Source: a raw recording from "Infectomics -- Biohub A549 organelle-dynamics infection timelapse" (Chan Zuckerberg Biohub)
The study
The archive films live A549 human lung adenocarcinoma cells carrying a fluorescent organelle reporter and a viral-infection sensor, in 3D over time by light-sheet and label-free microscopy, with and without flavivirus. With this marker there are nine fields with Zika virus (MOI 5, well B1) and nine uninfected fields (well A1). Fields of one well can overlap and are not independent replicates.

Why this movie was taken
It is one field of the Zika condition, not chosen for what it shows; it may be uneventful. Top panel: fluorescence, green = SEC61B (endoplasmic reticulum), magenta = mCherry infection sensor. From general knowledge, not the record, such sensors are anchored in the ER and move into the nucleus once the viral protease cuts them. Bottom: label-free phase of the same field, one plane. 55 frames, 30 min apart, 3 to 30 h after infection (taking the archive's 'hours post perturbation' as the first frame); virus was added before filming. 0.186 µm per pixel, about 167 µm across. Fluorescence is a projection that may not span the cells' whole depth, with fixed contrast and gamma 0.7; the brightest parts can saturate. Bleaching, drift and focus are uncorrected.

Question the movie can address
Do sensor distribution, ER signal and cell shape change over this period, and if so when and in which cells?

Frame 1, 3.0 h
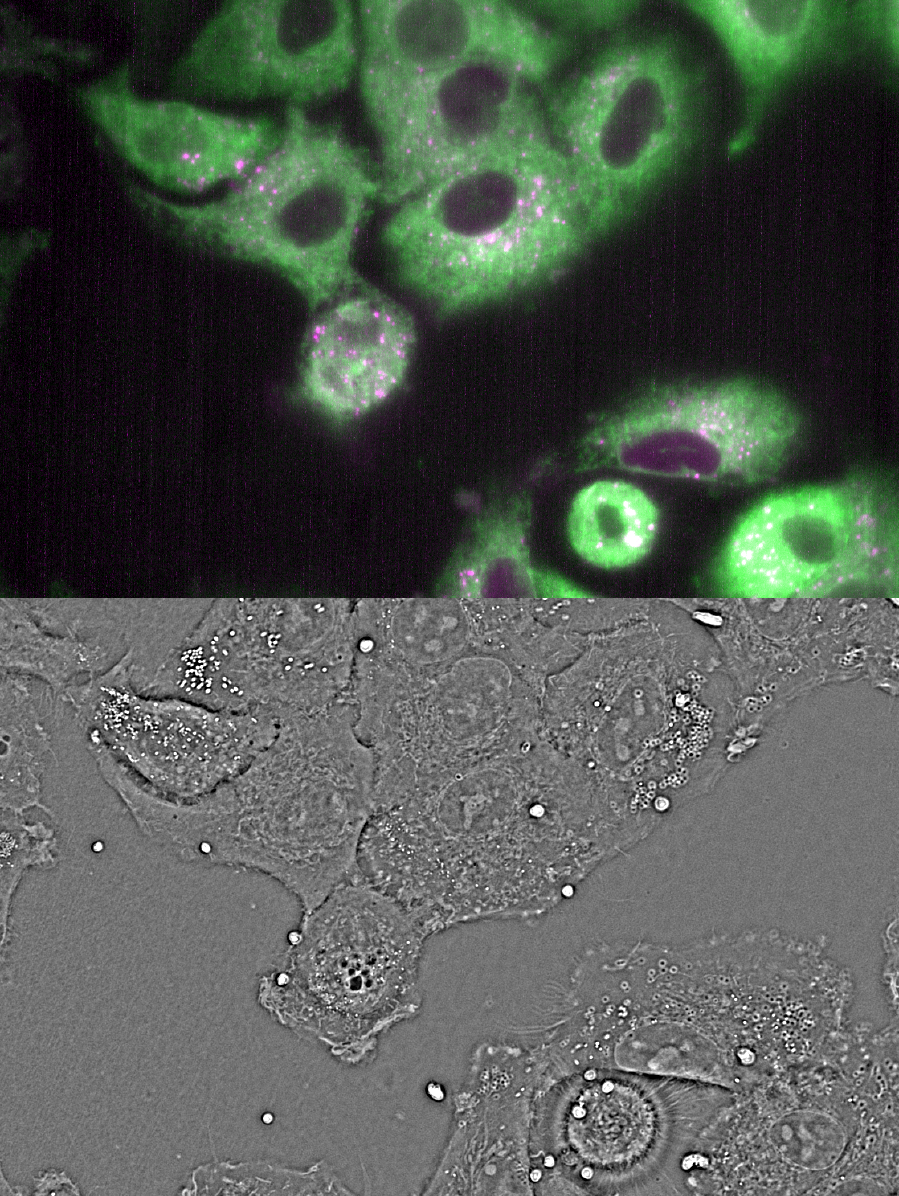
These A549 lung carcinoma cells carry two readouts of one compartment, the endoplasmic reticulum, where Zika translates its polyprotein and builds replication sites on remodelled membrane. SEC61B, a translocon subunit, marks the ER. The mCherry sensor is probably ER-anchored until the viral NS2B-NS3 protease cuts it, so a rise in nuclear mCherry would report viral protein production in that cell.

At 3 h, incoming genomes have probably only begun translation, and most cells look as uninfected cells would: spread, with SEC61B filling the cytoplasm around ER-free nuclei that contain nucleoli in phase. The sensor sits mostly in puncta, often clustered beside the nucleus. These may be aggregates or lysosomal turnover of the reporter rather than infection. The bean-shaped nucleus in the lower group and that of a neighbour at the field edge already hold a faint diffuse sensor signal; at this hour that could be background leakage or uneven expression, so it is the baseline to compare against.

Beside the bean-shaped nucleus, one cell has rounded up on radiating retraction fibres, its SEC61B packed into a bright ring. That fits mitosis, with ER excluded from the spindle region, but early detachment or death could look similar. At the upper colony's free edge, a compact, vacuolated cell extends a ruffled margin into open space.

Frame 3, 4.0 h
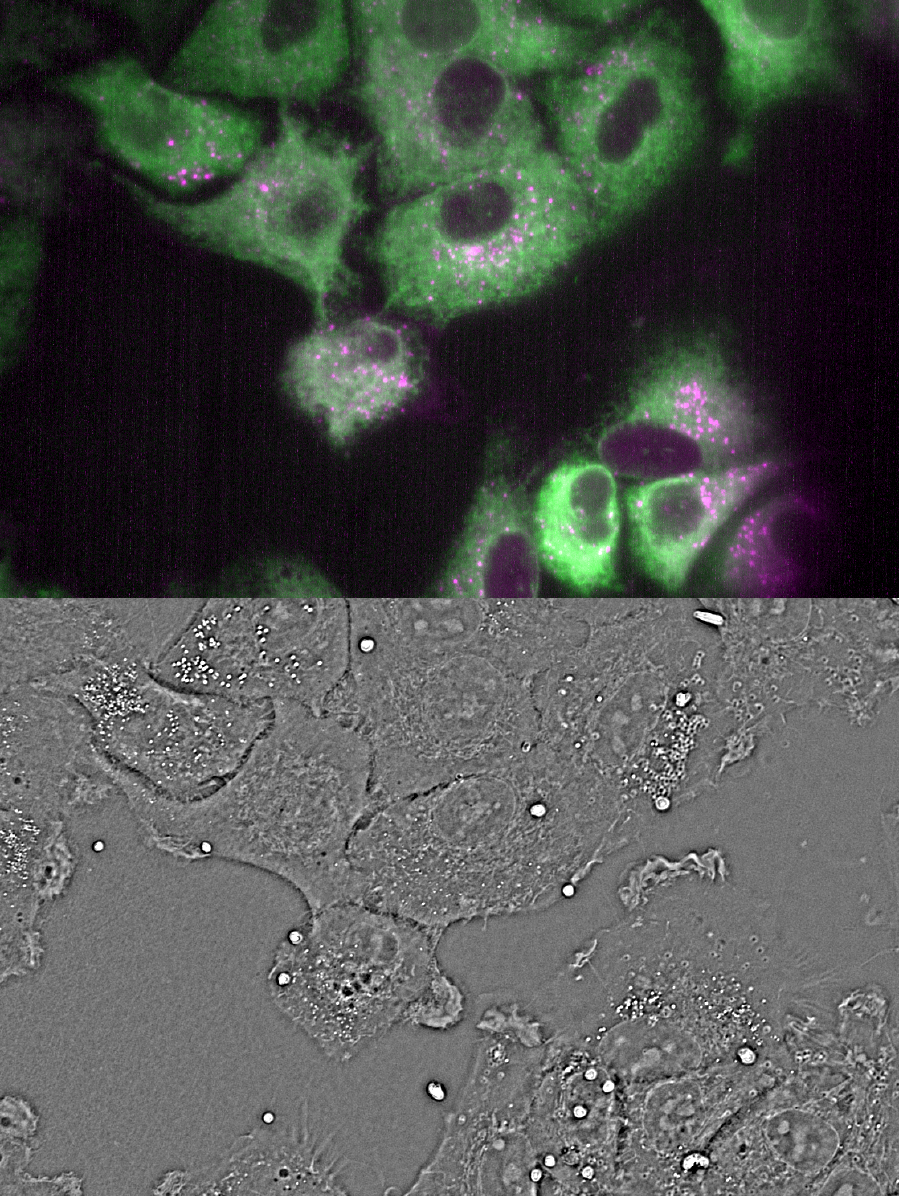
The rounded cell was dividing, which settles the earlier doubt: by 3.5 h it had become two daughters, and by 4 h both are flattening, with retraction fibres gone and SEC61B outlining each re-formed nucleus. The ER that was packed around the spindle region has been shared between them and is spreading again with the cytoplasm. Both daughters received sensor puncta, so these bodies survive division. Zika exposure has therefore not blocked mitosis here, although this cell's own infection status is unknown.

The neighbour with the bean-shaped nucleus pushes a ruffled lamella into open space while its puncta gather more tightly beside the nucleus, perhaps by transport toward the centrosome. The vacuolated cell also spreads, keeping only a narrow link to the colony. Nuclear sensor shows no clear rise above baseline, so protease activity is not yet evident. SEC61B dims sharply in the cell beside the daughters, but its phase-intact nucleus and the edge-wide fading suggest uneven illumination rather than ER loss.

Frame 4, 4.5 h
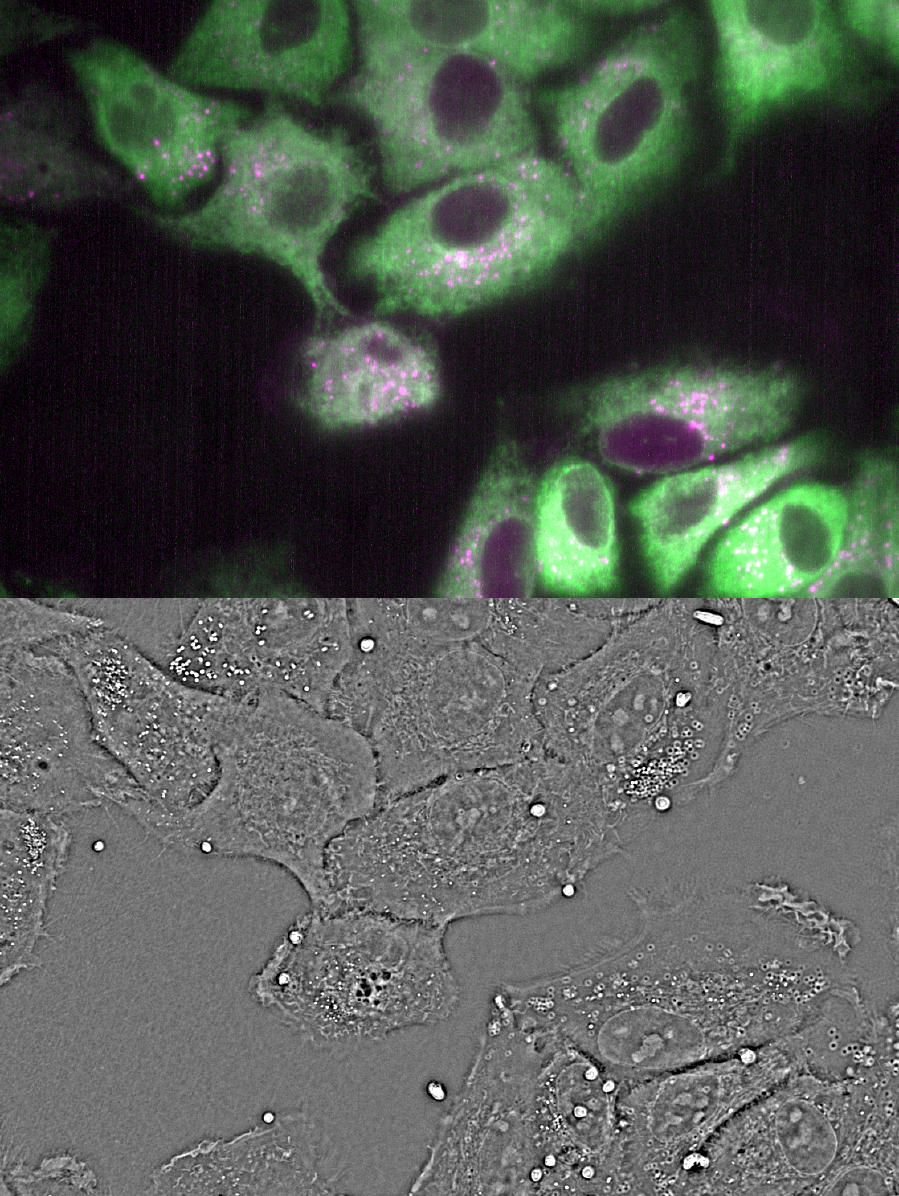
The bright SEC61B signal has returned in the cell beside the daughters, confirming that its loss at 4 h was an illumination effect and not ER damage. Its ER and sensor puncta surround an intact nucleus, so half-hour intensity jumps near this edge should not be read as infection.

Both daughters continue to re-spread. The one nearer this cell has drawn out into a wedge between its neighbours, with ER and puncta extending into the taper. Above them, the cell with the bean-shaped nucleus has elongated along the group's free border, its ruffle shifting toward one end and its ER spreading beneath the new shape. This is probably actin-driven lamellar reorganisation. Its nucleus holds perhaps slightly more diffuse sensor, but the change is too small to separate from the illumination shift, so protease activity remains unproven.

The vacuolated cell has swapped its ruffle to the opposite side and keeps its vacuoles, so it is still motile and shows no sign of lysis.

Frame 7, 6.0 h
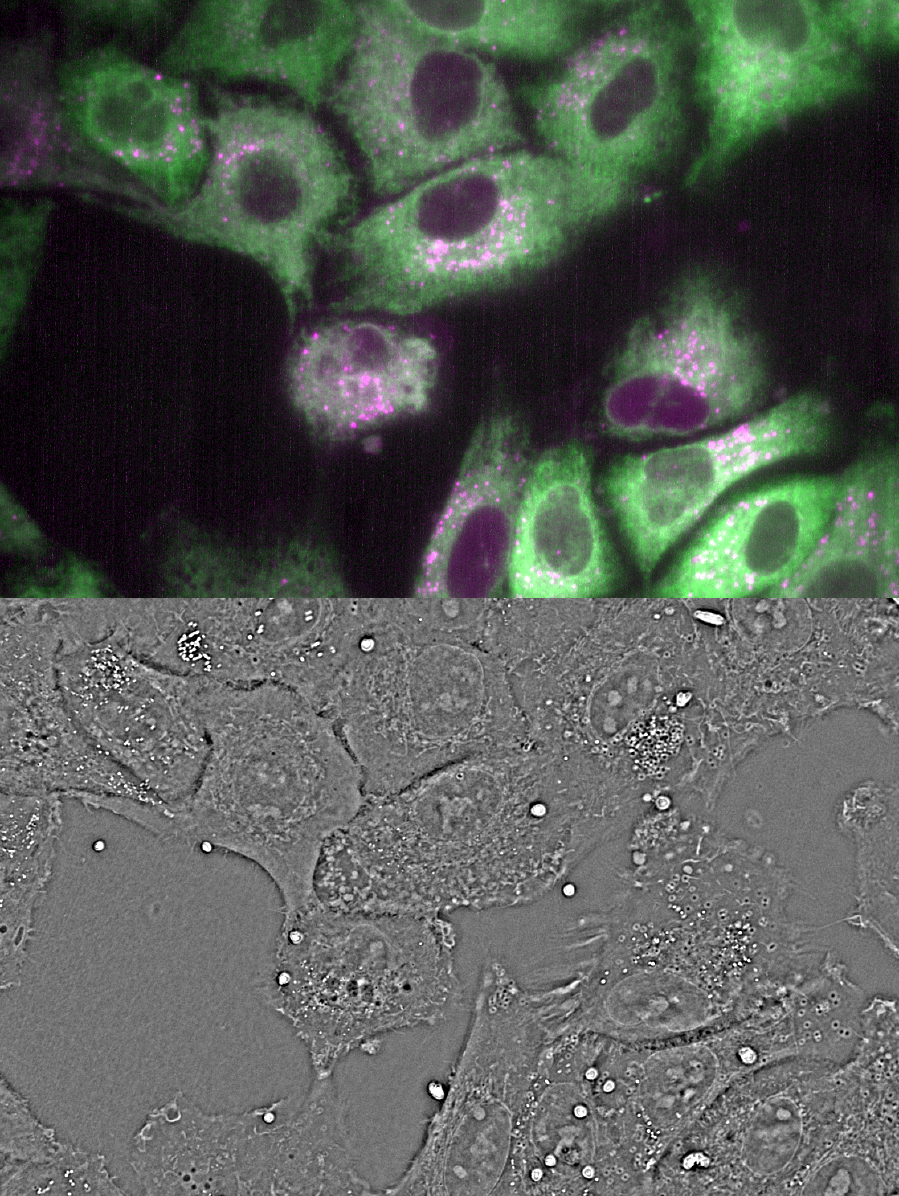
The cell with the bean-shaped nucleus is crossing the gap. By 5 h it has swung its lamella away from the group's border toward the upper colony, with its ER and puncta following, and by 6 h its margin appears to meet that colony while retraction fibres remain on its flank. Its nucleus develops a notch at 5.5 h, then a faint SEC61B-positive line across it at 6 h. That is probably a fold of the nuclear envelope, perhaps from cytoskeletal strain; a spread cell with persistent nucleoli argues against mitosis. Diffuse nuclear sensor shows no clear step above baseline, so protease cleavage is still not evident.

The daughters' nuclei look larger and their SEC61B less intense as they flatten, as expected when compact ER spreads thinner after division.

The vacuolated cell gains a narrow bridge to a cell advancing from below. Its SEC61B now surrounds several clear gaps, consistent with vacuoles displacing ER. Its intact nucleus and adhesion argue against lysis, and nothing here ties the vacuoles to Zika.

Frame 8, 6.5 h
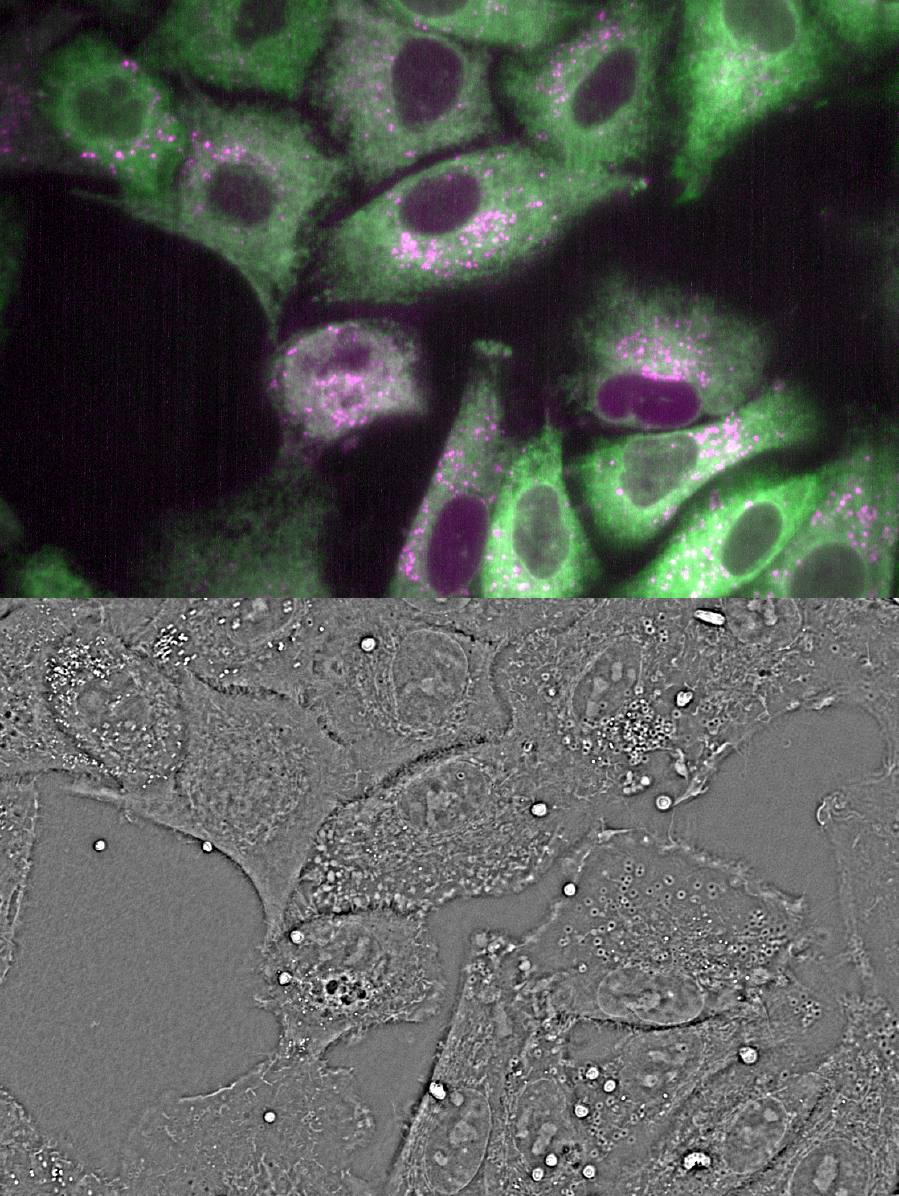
The cell with the bean-shaped nucleus has broadened its lamella instead of continuing across the gap. The flank that carried retraction fibres at 6 h is now covered by spread cytoplasm, and the narrow protrusion toward the upper colony has become a wide, ruffled fan whose margin only just reaches that colony. SEC61B and sensor puncta spread into the fan, while the nucleus stays at the rear beside the lower group. This layout resembles a migrating cell. The SEC61B line across its nucleus has shrunk to a notch, which supports a reversible envelope fold rather than division. Nuclear sensor shows no clear rise.

The slender cell nearby lengthens toward this fan, with SEC61B now bright in its knobbly tip, so ER has probably followed the protrusion or been concentrated as the tip thickened.

The vacuolated cell keeps its vacuoles clustered by an intact nucleus, and its bridge to the cell below has widened. These changes look like ordinary motility, not evident infection damage.

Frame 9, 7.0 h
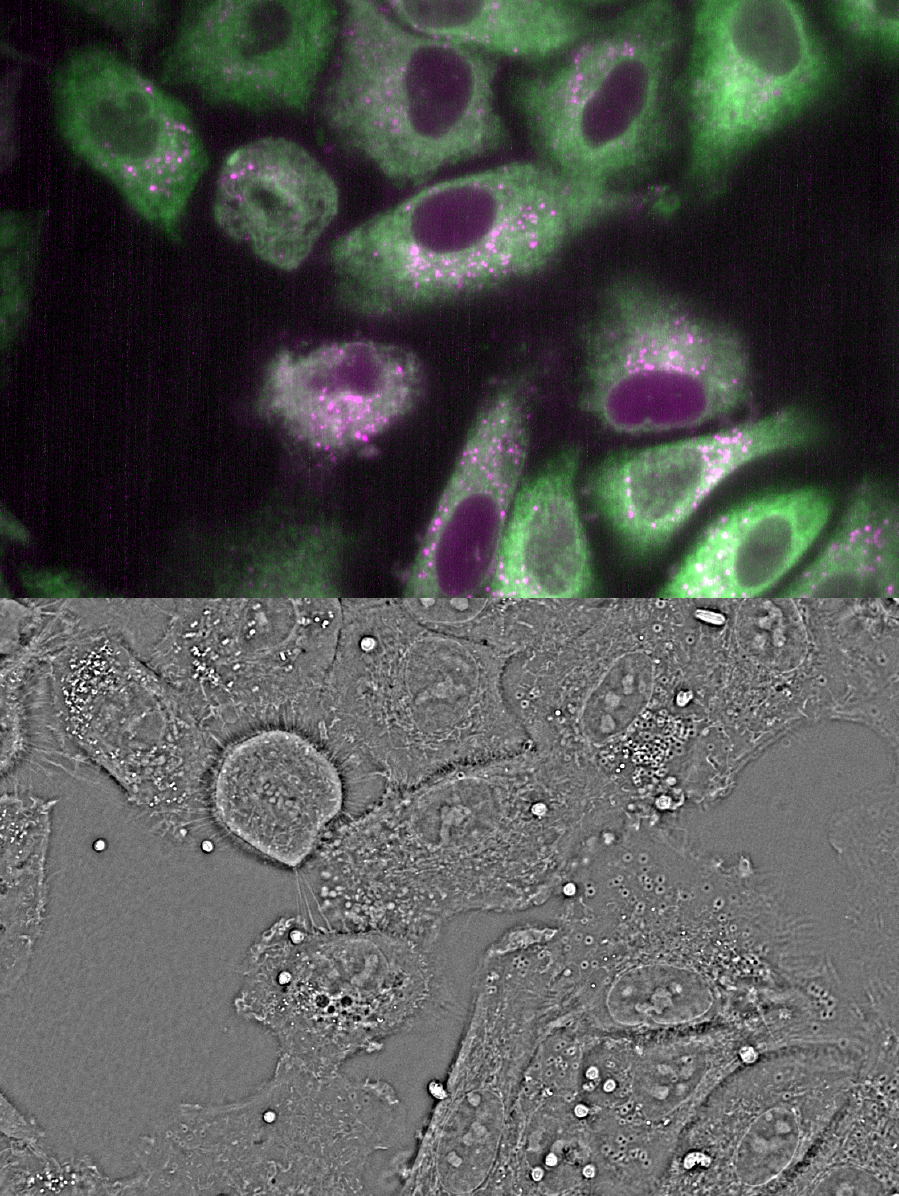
A spread cell in the upper colony has rounded up within half an hour, most likely to enter mitosis. At 6.5 h it still covered the colony's free edge, with a long tail reaching the vacuolated cell; its indistinct, granular nucleus in phase may already have been condensing chromatin. Now retraction fibres radiate from a compact body, and SEC61B surrounds a small central clearing instead of an intact nucleus, as expected if the envelope has broken down and ER is pushed away from the spindle and chromosomes. Death is less likely without blebbing, but division is not yet seen. Its withdrawal has reduced the vacuolated cell's link to the colony to a few thin fibres.

The fan of the cell with the bean-shaped nucleus loses its crisp ruffled border, so its spreading has paused or partly reversed, and its nuclear notch shrinks further. The slender cell's ER-rich tip has also gone, with only a ruffle remaining. Diffuse nuclear sensor looks slightly stronger in several cells, but too little to call cleavage.

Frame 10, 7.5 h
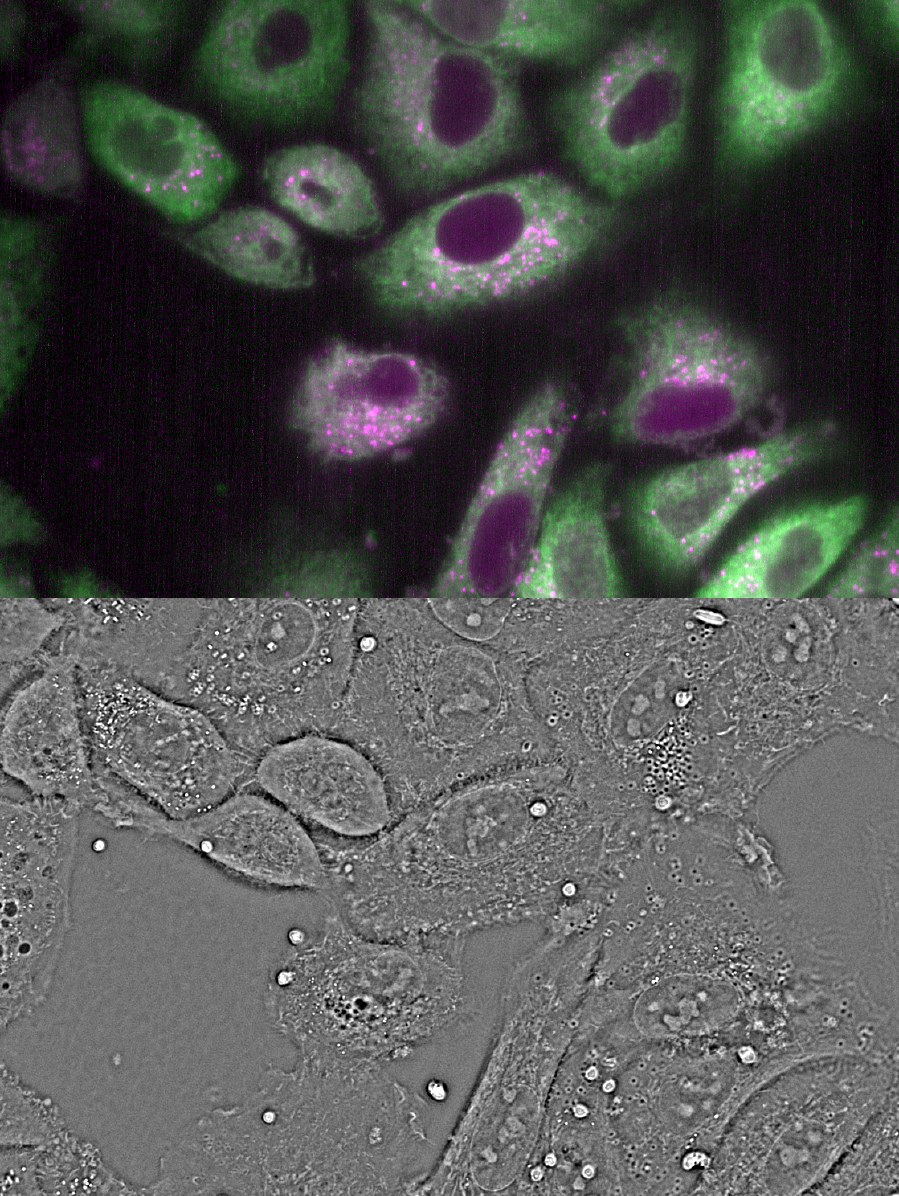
The rounded cell has completed division, confirming that its rounding at 7 h was mitosis and not death. Within half an hour, cytokinesis has produced two compact daughters. One is already tapering along the colony's free edge, the other is still thick and lens-shaped. SEC61B surrounds a small clearing in each, as expected when ER closes around newly gathered chromosomes and helps rebuild the nuclear envelope. Both daughters inherited sensor puncta, so a second cell in this exposed culture has passed through mitosis, though its own infection is unknown.

The bean-shaped nucleus has nearly lost its notch, which fits release of a transient envelope fold. Fine SEC61B-positive loops now lie beside it at the cell's trailing margin, perhaps ER left in a retracting edge. The slender cell's tip ruffle has gone as it stretches toward that cell's fan.

The vacuolated cell remains adherent. Sensor may be starting to shift into nuclei: typical nuclear signal has moved from 0.56 of the surrounding cytoplasm at 6.5 h to 0.63, while nuclei in the uninfected well stay at 0.50 to 0.57. The step is small and uneven between cells, so protease cleavage is only hinted at. The field-wide displacement is stage drift, not migration.

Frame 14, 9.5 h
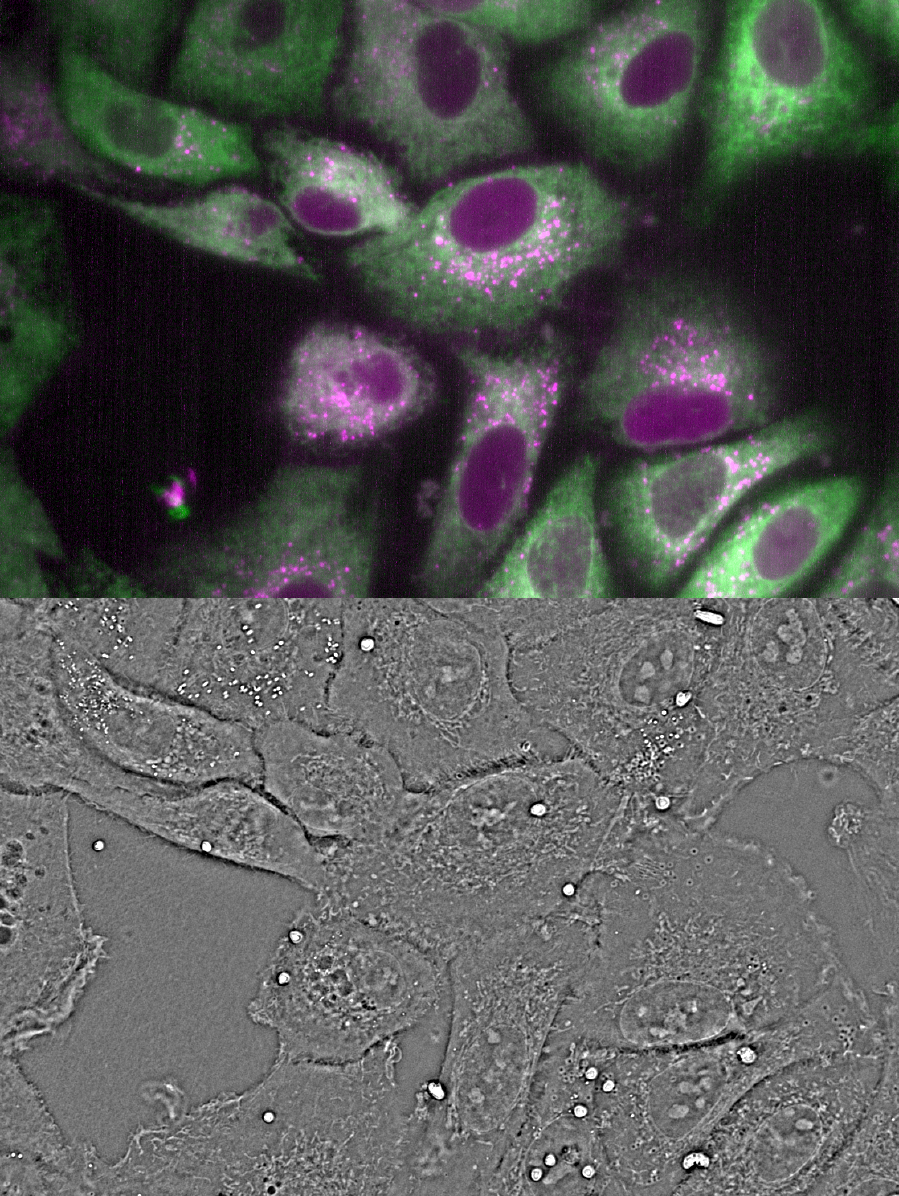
Sensor is now moving into nuclei across the field, in dividing and undivided cells alike. Typical nuclear signal has climbed from 0.63 of the surrounding cytoplasm at 7.5 h to 0.83, while nuclei in three uninfected fields stay near 0.6 or lower. A ratio within each cell discounts bleaching and illumination, and the uninfected cells argue against leakage, so viral protease activity is the likeliest cause. The bean-nucleus cell leads; one of the first daughters in the lower group lags.

The new daughters rebuild interphase nuclei at the same time. At 7.5 h SEC61B surrounded only a small clearing in each. By 8.5 h the thicker daughter has a round, sensor-filled nucleus, which enlarges to an oval by 9.5 h as the cell flattens; its tapering sister shows a weaker signal. Uninfected daughters rebuild dark nuclei, so this filling implies that soluble, probably cleaved sensor was available for import.

Spreading has resumed in the bean-nucleus cell, whose fan regains a ruffled border. The slender cell's tip broadens, drawing ER and puncta forward until it nears the colony. The vacuolated cell's phase-dark vacuoles look larger, but it remains adherent.

